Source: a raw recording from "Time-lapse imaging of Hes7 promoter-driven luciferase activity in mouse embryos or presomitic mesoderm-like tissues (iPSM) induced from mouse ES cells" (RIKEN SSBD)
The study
The dataset concerns the mouse segmentation clock, which times somite formation from the presomitic mesoderm (PSM). Most recordings show Hes7-promoter luciferase in iPSM colonies or in PSM explants from E10.5 embryos, with or without the BET inhibitor I-BET 151.

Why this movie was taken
It is a separate, untreated recording of several iPSM colonies cultured together on a gelatin-coated dish from day 4 of differentiation. They were induced from E14TG2a ES cells (2 days BMP4, then CHIR99021 + LDN193189). Grey is nuclear H2B-mCherry driven by the promoter of Msgn1, a PSM marker; brighter means more accumulated reporter, which may outlast promoter activity. The channel is inferred from the file name and appearance. There is one panel and no bright-field, so cells without reporter are not visible. 107 frames, 15 min apart, cover 0 to 26 h 30 min. Pixel size is uncertain (1.24 µm per source pixel is listed but seems too small). The image is enlarged 4x with one fixed contrast; the brightest regions are saturated and carry no intensity detail.

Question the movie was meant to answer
The record states none; presumably, how do the colonies and their Msgn1 reporter signal behave over about a day of culture together?

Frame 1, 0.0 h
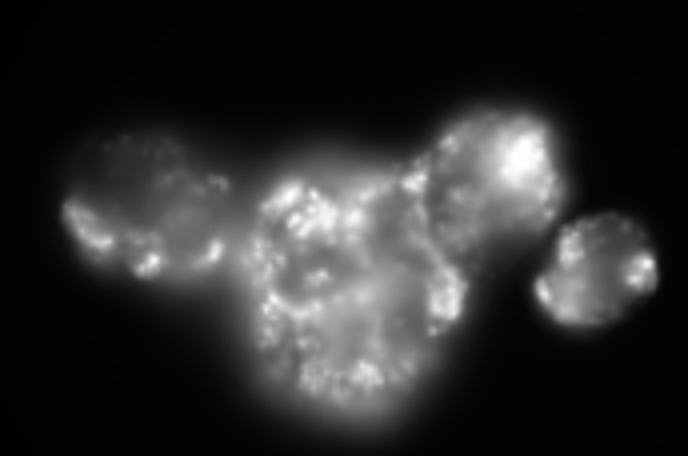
These are colonies of mouse ES cells steered toward presomitic mesoderm, the tailbud tissue that is cut into somites. CHIR99021 activates Wnt signalling and LDN193189 blocks BMP receptors, together favouring paraxial over lateral mesoderm. In embryos, Wnt and Tbx6 switch on Msgn1, a transcription factor that drives progenitors into PSM fate and supports their motility; it falls as cells mature toward somites. Hes7 oscillates in this tissue every 2–3 h, but this movie does not report that clock. H2B-mCherry is built into chromatin and is long-lived, so it records which cells have expressed Msgn1 and where they go better than it records promoter shut-off.

At day 4 many cells have already activated Msgn1, but unevenly. Strongly labelled clusters sit mostly along colony margins and seams, while interiors are dimmer; these may hold cells with less reporter, or nuclei blurred out of focus in thick tissue. The largest mass has several lobes and abuts a rounded neighbour along a labelled seam, so these colonies are probably in contact or starting to merge. One dimmer colony, labelled mainly along one edge, lies close to the central mass, and a small round one is still separate. The coming day will show whether they fuse, spread on gelatin or re-pattern their Msgn1-positive cells.

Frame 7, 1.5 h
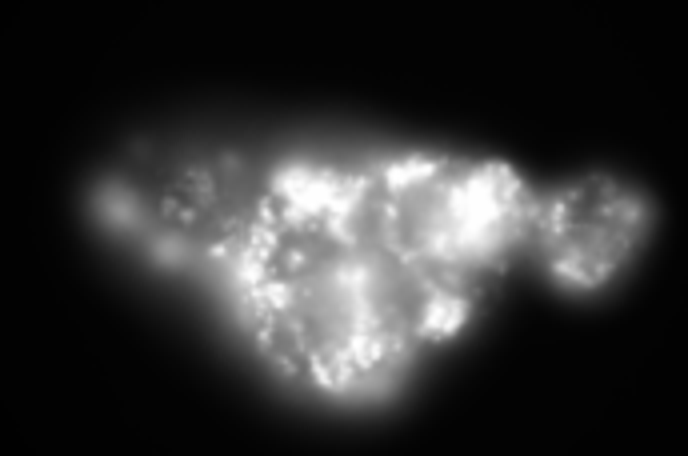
The colonies are pulling together into one tissue, supporting the earlier guess that merging had begun. The rounded neighbour sinks into the central mass, the notch between them flattens, and their labelled seam becomes less distinct. The small separate colony closes its gap at about 0.8–1.0 h and is now joined by a narrow neck, although blur hides whether its cells truly adhere. The dimmer colony also draws inward.

This is too quick for growth by division. In other cell aggregates, cadherin adhesion and actomyosin tension shrink exposed surface, so touching clusters coalesce like droplets; that probably drives this too, with weak attachment to gelatin letting whole colonies move.

The central tissue brightens, and new reporter probably contributes. The light summed over the whole field rises by about 13% while almost nothing is saturated, and stacking nuclei in depth should redistribute light rather than add it; moving into a better-lit part of the field could add a little. Compaction probably sharpens the local gain. The outer clusters of the dim colony and the small colony blur and fade, more likely from tilting or lifting out of focus than from Msgn1 shut-off, given how long-lived H2B-mCherry is.

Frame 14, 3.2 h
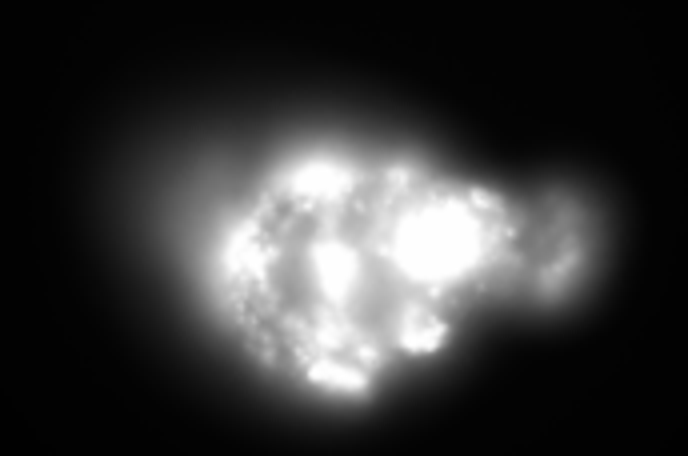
The aggregate keeps contracting into one compact, rounder body, probably thickening as its footprint shrinks. The dim colony's resolvable nuclei give way to a diffuse glow against the main mass by about 2.5–2.8 h, so it is probably being drawn over or under the larger tissue. The small colony moves inward and its neck broadens, as expected if adhesion is widening the contact, though it too leaves focus.

Labelled cells now concentrate in two interior cores. The patch in the former rounded neighbour becomes a smooth, saturated disc by about 2.5 h, and the streak between the main mass's lobes thickens into a wedge. Nuclei around these cores brighten much less. That local pattern suggests labelled cells heaping up in depth, perhaps as margin and seam cells are folded inward. Local Msgn1 activation could add to it, since new mCherry can mature within this time, but division alone is too slow. Saturation hides further change in both cores.

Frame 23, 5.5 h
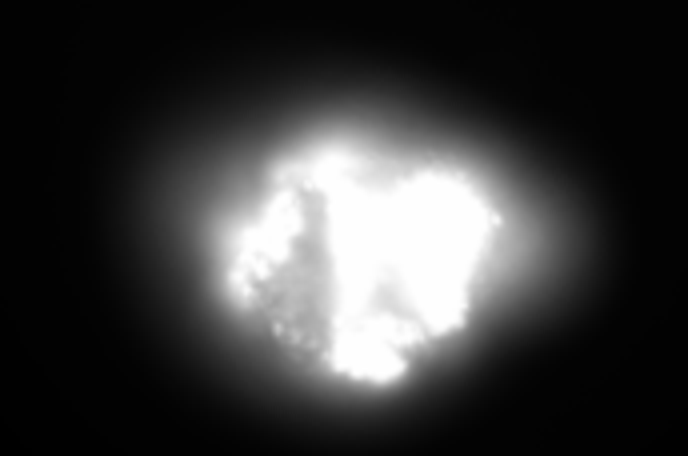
The colonies now behave as one compact tissue in which Msgn1-reporter cells form a nearly continuous domain. The small colony is drawn in against the former rounded neighbour: its neck disappears and its nuclei dissolve into a diffuse glow by about 4.5–4.8 h. It has probably slid partly over or under the larger tissue, as the dim colony seemed to do.

The two cores enlarge steadily, meet at about 4.5–4.8 h and then reach the labelled clusters at the margin. Those clusters stay largely in place, so inward folding of margin cells now looks less likely to be the main cause. Continued reporter accumulation in Msgn1-expressing cells, combined with thickening and overlap, fits better, though saturation prevents separating them.

One lobe stays dim between its labelled outer margin and a sharp, straight border with the bright domain. This border suggests little mixing across the old lobe boundary, with the dim side holding either fewer reporter-positive cells or thinner tissue.

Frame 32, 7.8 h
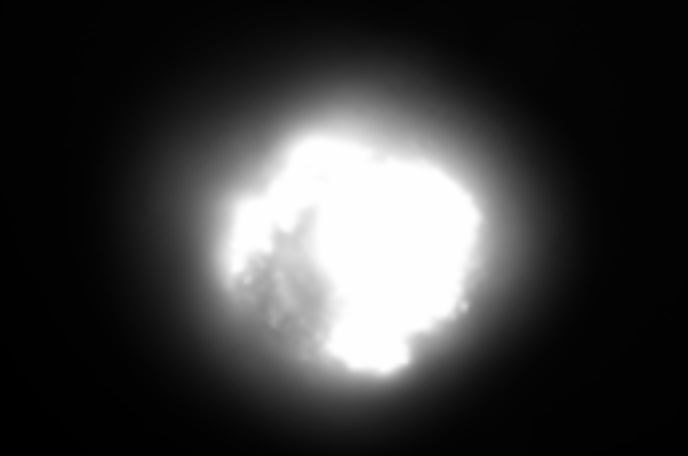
The former colonies are rounding into a single mass, and the small colony is now almost absorbed: its diffuse glow steadily draws in against the former rounded neighbour, whose flank changes from angular to smoothly convex by about 7.5 h. This fits continued coalescence under cell adhesion and cortical tension, though the small colony could equally be sliding out of view above or below.

The Msgn1-reporter domain becomes more continuous. The last dim pocket between its cores fills by about 7.5 h, and the labelled margin of the dim lobe joins it across the lobe's upper part. Reporter accumulation and tissue thickening probably both contribute. The dim lobe shrinks but keeps scattered, resolvable labelled nuclei, so it is not devoid of reporter-positive cells. Its once-straight border now bulges and is partly bridged, weakening my earlier reading of limited mixing there.

Between 7.5 and 7.8 h the upper margin shifts abruptly and a notch opens beside the lobe's outer cluster. That is probably tissue slipping or tilting, since Msgn1 expression cannot change so fast.

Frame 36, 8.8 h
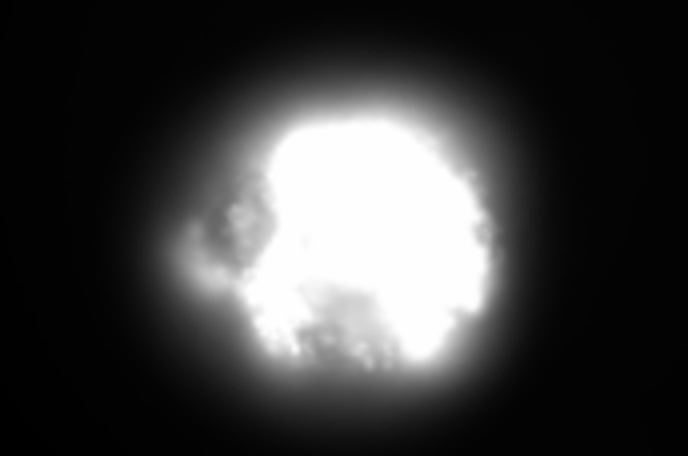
The merged mass is now turning as one body, with its lobes keeping their relative order. The dim lobe and its labelled outer cluster swing around the perimeter in the same direction as the protruding bright lobe; the mass as a whole turns by about 35°, mostly after 8.0 h. This supports the earlier reading of slipping tissue and implies weak attachment to gelatin. Uneven traction or contraction could supply the torque, though medium flow or some tilting remains possible.

At the notch behind the outer cluster, dimmer tissue emerges: a faint patch at 8.2 h, resolvable labelled nuclei at 8.5 h, then a broader fringe beside a blurred tongue. The labelled outline widens by about 7% in the same hour. Nuclei carrying accumulated H2B-mCherry cannot arise by division this fast, so this is probably tissue previously hidden above, below or out of focus, perhaps part of the dim colony. If so, overlap had made fusion look more complete than it was. Meanwhile the opposite margin smooths into a continuous curve, so rounding continues there.

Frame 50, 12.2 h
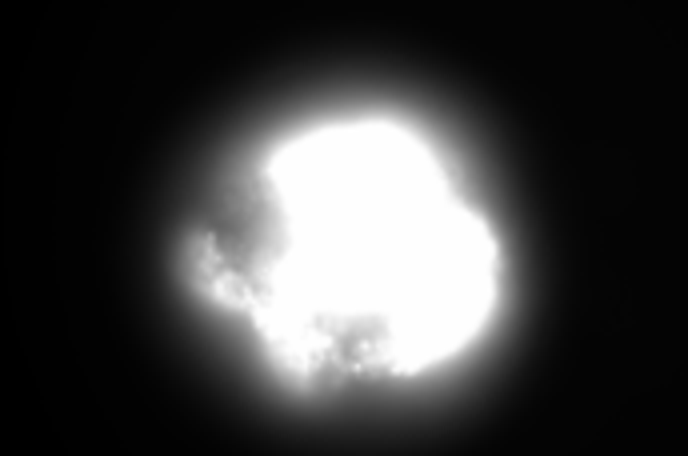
The merged tissue stops turning and settles into local remodelling: the dim lobe and its outer cluster now hold nearly the same places around the perimeter. That suggests the earlier torque has faded or the mass has regained some grip on the gelatin.

The bright Msgn1-reporter domain advances into the dim lobe, mostly before about 10.5 h, then nearly stalls. Reporter accumulation, thickening or overlap could each do this. Labelled nuclei inside the lobe change arrangement between frames, consistent with motile PSM-like cells, though single nuclei cannot be followed.

The flank beside the protruding lobe loses its notch by about 10.5 h, as expected if surface tension is rounding it. Rounding is not uniform, however: a shallow dent forms farther along this side by 11.8 h.

The tongue resolves into individual labelled nuclei, briefly at 9.2–10.0 h and clearly at 12.2 h, so it is reporter-positive tissue apparently continuous with the main margin. The neighbouring fringe blurs, so probably its depth differs or the tissue is tilting.

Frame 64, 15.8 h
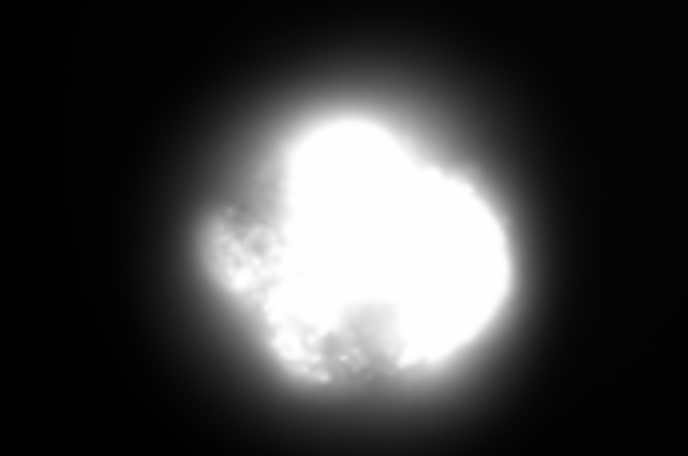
The merged tissue is being reshaped rather than only rounding up, mostly after about 14 h. The bright lobe next to the fringe narrows into a dome, while the dent on its far side moves toward its tip and deepens again by 15.8 h; the neighbouring flank bulges into a smooth curve. The tongue and the dent shift toward this lobe from opposite sides, so this is not whole-body turning. Uneven cortical contraction or cell flow between lobes probably drives it, although tilting could contribute.

Along the tongue and adjoining margin, the saturated domain gives way to a broader band of resolvable labelled nuclei. Long-lived H2B-mCherry should not fall this fast through Msgn1 shut-off, so the tissue has probably thinned, lost overlap or come into focus. That makes thickness and depth a larger part of the earlier brightening here. The dim lobe's inner part meanwhile becomes a smooth glow behind its resolved outer nuclei, probably lying at another depth.

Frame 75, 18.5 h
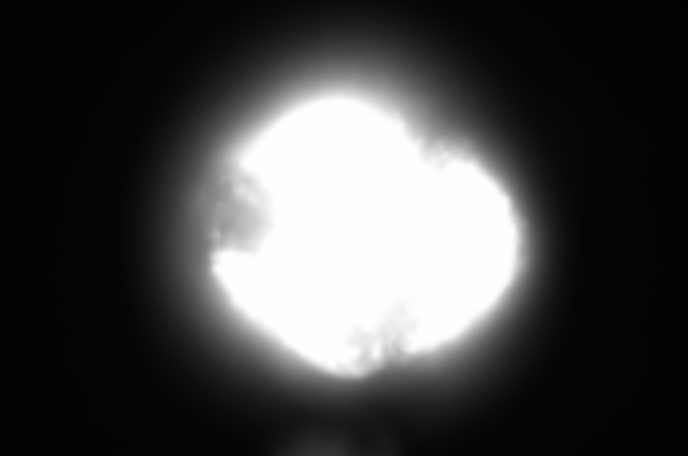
The merged tissue holds its arrangement until about 17.5 h, then shifts abruptly. By 17.8 h, within one 15-minute interval, the tongue and adjoining margin change from resolvable labelled nuclei to saturated signal, the dome-shaped lobe broadens toward them, and the dim lobe shrinks to a small cleft. The saturated area grows by over a third while the field's recorded signal gains only about 5% (clipping hides part of any gain), so tissue and light were probably repositioned; neither H2B-mCherry accumulation nor division is this fast. Margins sharpen all around the mass together, so vertical settling or a focus change probably contributed. Tilting or sliding would explain why brightening is uneven: the fringe between dome and tongue stays dim, becoming an enclosed pocket by 18.5 h. The tongue's quick reversal favours overlap or depth over the lasting thinning I suggested at 15.8 h.

Across the mass, labelled nuclei emerge along the dent from about 17.0 h, leaving a small dimmer cleft by 18.5 h, so lobes remain partly distinct. The mass also turns by about 10° by then.

A faint, defocused body is first seen beside the dim-lobe cleft at 17.8 h, together with the shift, then recedes. It is possibly a loose reporter-positive colony; an outside disturbance could have moved both.

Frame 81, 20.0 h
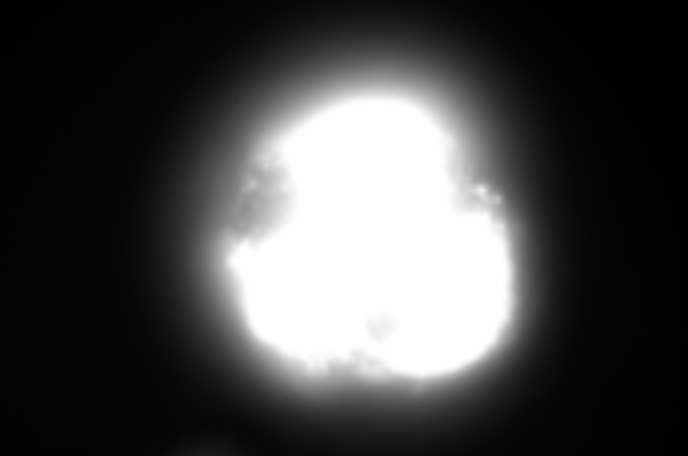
The merged tissue turns again, largely as one body and in the opposite sense to its earlier turns: the dim-lobe cleft, the dent and the fringe pocket all move in the same direction around the perimeter, fastest after about 19.5 h. They travel unequally (very roughly 10° for the pocket and 20–30° for the others), so the lobes must also be deforming or tilting. Uneven contraction against weak attachment to gelatin could drive this, but so could flow: the faint loose body drifts out of view and reappears by 20.0 h farther around the mass in the same sense.

Rounding does not win out. The dent on the far side of the dome widens and a few distinct bright nuclei appear there by 20.0 h. With the fringe pocket opposite, it leaves a neck below the dome.

At the dim-lobe cleft, remodelling is mixed: its inward arm closes, leaving an isolated dimmer spot by 20.0 h, while labelled nuclei spread along a flatter margin. Labelled tissue has probably moved in or stacked over the arm, although in nearly saturated signal a small gain would look the same.

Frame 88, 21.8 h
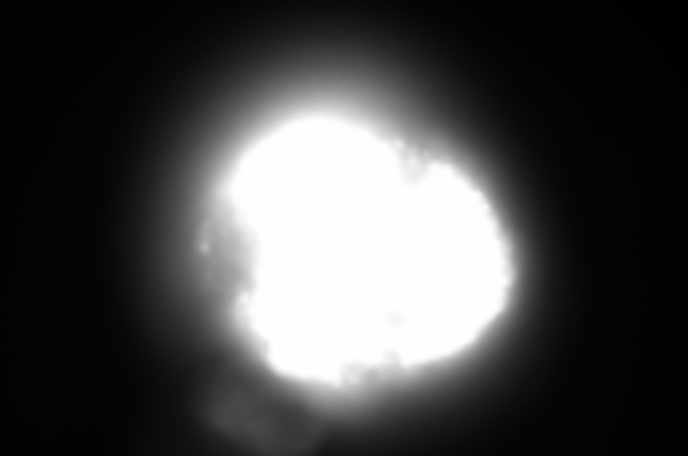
The merged tissue rocks and then swings back. It drifts roughly 10° farther in its previous sense by about 20.8 h and gives that up again by 21.2 h. Between 21.2 and 21.5 h the fringe pocket, dim-lobe cleft, dent and isolated spot all move the opposite way around the perimeter, by about 20–25°, then nearly stop. This leaves the mass close to its 18.5 h orientation. A whole-mass swing within 15 minutes fits slipping on weakly held gelatin or a push from outside better than gradual cell rearrangement.

The loose body may be involved: it moves in while the mass rocks back and comes close beside the margin between pocket and dim-lobe cleft at 21.2 h, just before the swing. A collision, or medium flow moving both, is plausible. It stays blurred, so neither adhesion nor Msgn1 reporter in it is certain; its glow could be light scattered from the bright mass.

The dent narrows to a small notch with resolvable labelled nuclei, so the neck below the dome broadens. Further coalescence or tilting could do this; the fringe pocket persists, so rounding remains incomplete.

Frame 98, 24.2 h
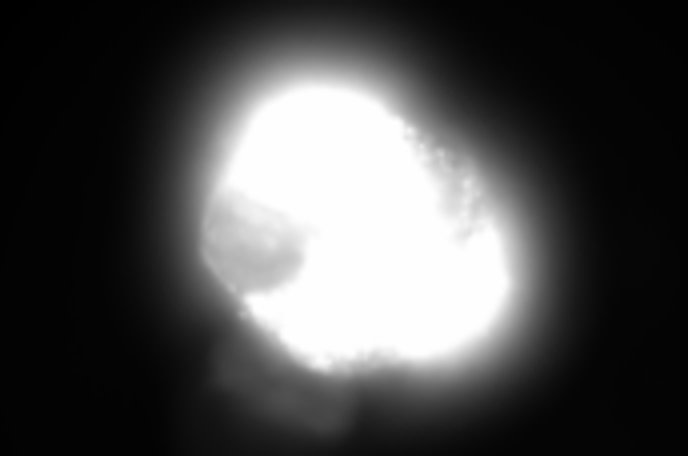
The merged tissue stops turning and deforms regionally, so its lobes stay partly distinct. The fringe pocket deepens steadily, most quickly before about 23.5 h, from a thin crescent into a rounded, dimmer region cutting well into the saturated domain. Msgn1 shut-off could hardly erase stable H2B-mCherry this quickly, and the field's summed signal does not fall, so bright tissue has probably thinned or slid aside. The smooth outer contour suggests that the pocket is a dim lobe rather than empty space.

Across the neck, the dent reopens into a broad band of resolvable labelled nuclei, so its narrowing at 21.8 h was not lasting coalescence. The dome extends outward between these two regions and the mass lengthens, its long-to-short axis ratio rising from about 1.15 to 1.3, so rounding reverses. Mouse ES-cell gastruloids also elongate (PMC5702072), but uneven contraction, cell flow or tilting could do the same here.

The dim-lobe cleft briefly shows more scattered nuclei at 22.2–22.5 h, then flattens. The loose body stays beside it and the adjoining margin for about two hours, making adhesion more plausible, though blur still hides any junction.

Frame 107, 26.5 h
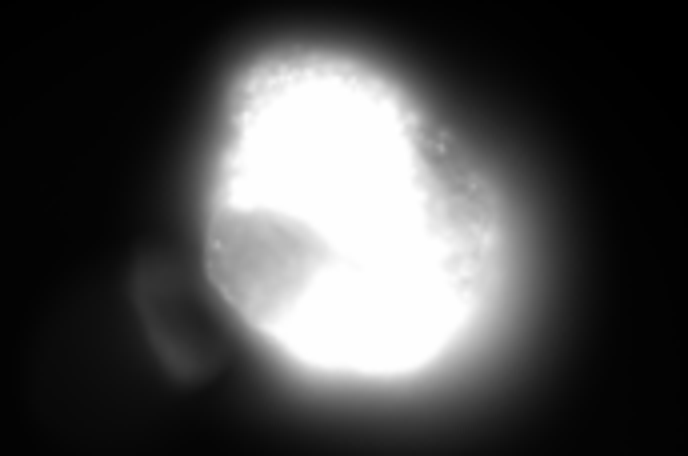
The lobes stay distinct rather than blending. By 25.0 h the fringe pocket sends a narrow dim furrow inward while the band at the dent lengthens, leaving a thinner bright neck below the dome. This arrangement then holds until 26.0 h, and the mass keeps its lengthened outline. The furrow probably marks thinner tissue or a seam between lobes, opened by uneven contraction or cell flow. The dim-lobe cleft's margin meanwhile becomes smoothly convex, so rounding succeeds locally.

After 26.0 h the mass probably tilts or slides: labelled nuclei become resolvable around the dome, those at the opposite end blur, and the pocket broadens as its furrow fades. Half an hour is too short for Msgn1 shut-off to clear H2B-mCherry.

The loose body slips along the margin, mostly by 25.5 h, and ends separated by a dark gap, so the firm adhesion I considered at 24.2 h now looks unlikely.

Over the day the colonies coalesce into one mobile, lobed mass that keeps strong Msgn1 reporter; its labelled outline, smallest at about 7.5 h, ends roughly a third larger, through growth, flattening or brighter margins. Saturation and stable mCherry leave current promoter activity unknown, and no somite-like segments are visible.

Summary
Wnt activation with BMP-receptor inhibition steers these mouse ES-derived colonies toward presomitic mesoderm, and long-lived H2B-mCherry marks cells that have expressed Msgn1. At 0 h, reporter-positive cells cluster mainly at margins and seams of several colonies. Between 0.8 and 7.8 h the colonies contract into one compact mass, probably through cell adhesion and cortical tension. Two bright cores enlarge, meet by about 4.5–4.8 h and form a nearly continuous domain; reporter accumulation and tissue thickening probably both contribute. The mass then alternates between quieter spells and movement. It turns by about 45° from 7.5 to 8.8 h, reshapes its lobes after 14 h, shifts abruptly between 17.5 and 17.8 h, turns the other way by about 20° up to 20.0 h and swings back by 20–25° at 21.2–21.8 h. These movements suggest weak attachment to gelatin, although outside disturbance is possible. After 8 h the labelled outline widens, ending about a third larger. From 22 h a dim pocket deepens, the dome extends and the mass lengthens to an axis ratio of about 1.3, so rounding reverses. A blurred loose body approaches but ends separated by a gap. No somite-like segments are visible.

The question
The movie answers the presumed question partly. Colony behaviour is fairly clear: several colonies at 0 h become one compact mass by 5.5–7.8 h, which stays mobile and lobed through 12.2, 20.0 and 26.5 h. Labelled nuclei show that reporter-positive tissue persists to the end. Reporter probably accumulates early on: the field's summed signal rises by nearly a fifth in the first 2.5 h, with under 2% of the field saturated, and overlap should not add light. After that, saturation hides how much is more reporter per cell and how much is more cells. Local brightness also depends on overlap and focus, and several later dimmings reverse within half an hour to a few hours, so they more likely reflect tissue position than Msgn1 shut-off. Current promoter activity, Hes7 oscillation, true tissue fusion and unlabelled cells cannot be judged.

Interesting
1. The merged mass turns in episodes and changes direction (one way at 7.5–8.8 h, the other at 18.5–20.0 h, and back at 21.2–21.8 h). Motile PSM-like cells might generate torque, or medium flow and collisions might push a loosely held tissue. The loose body appears with the shift at 17.8 h and lies alongside just before the 21.2 h swing, which makes outside disturbance at least as likely for the later turns. The motion is fairly certain, its cause is not. Tracking beads in the medium, firmer substrates and myosin inhibition would help separate these.

2. Dim regions with sharp borders persist or reappear (5.5 and 26.5 h) despite coalescence. They could be Msgn1-low cells that sort by adhesion, unmixed colonies, or simply thinner tissue. I have low confidence in sorting. Colonies carrying different constitutive nuclear labels, imaged in 3D with cadherin and Tbx6 staining, would test it.

3. Reporter-positive cells begin mainly at margins and seams (0 h). Edge cells might receive more CHIR99021 or LDN193189 or feel different tension, though blurred interiors could mimic this. I have moderate confidence in the pattern and low confidence in its cause. Sectioned colonies with Msgn1 in situ hybridisation and a Wnt reporter would test it.

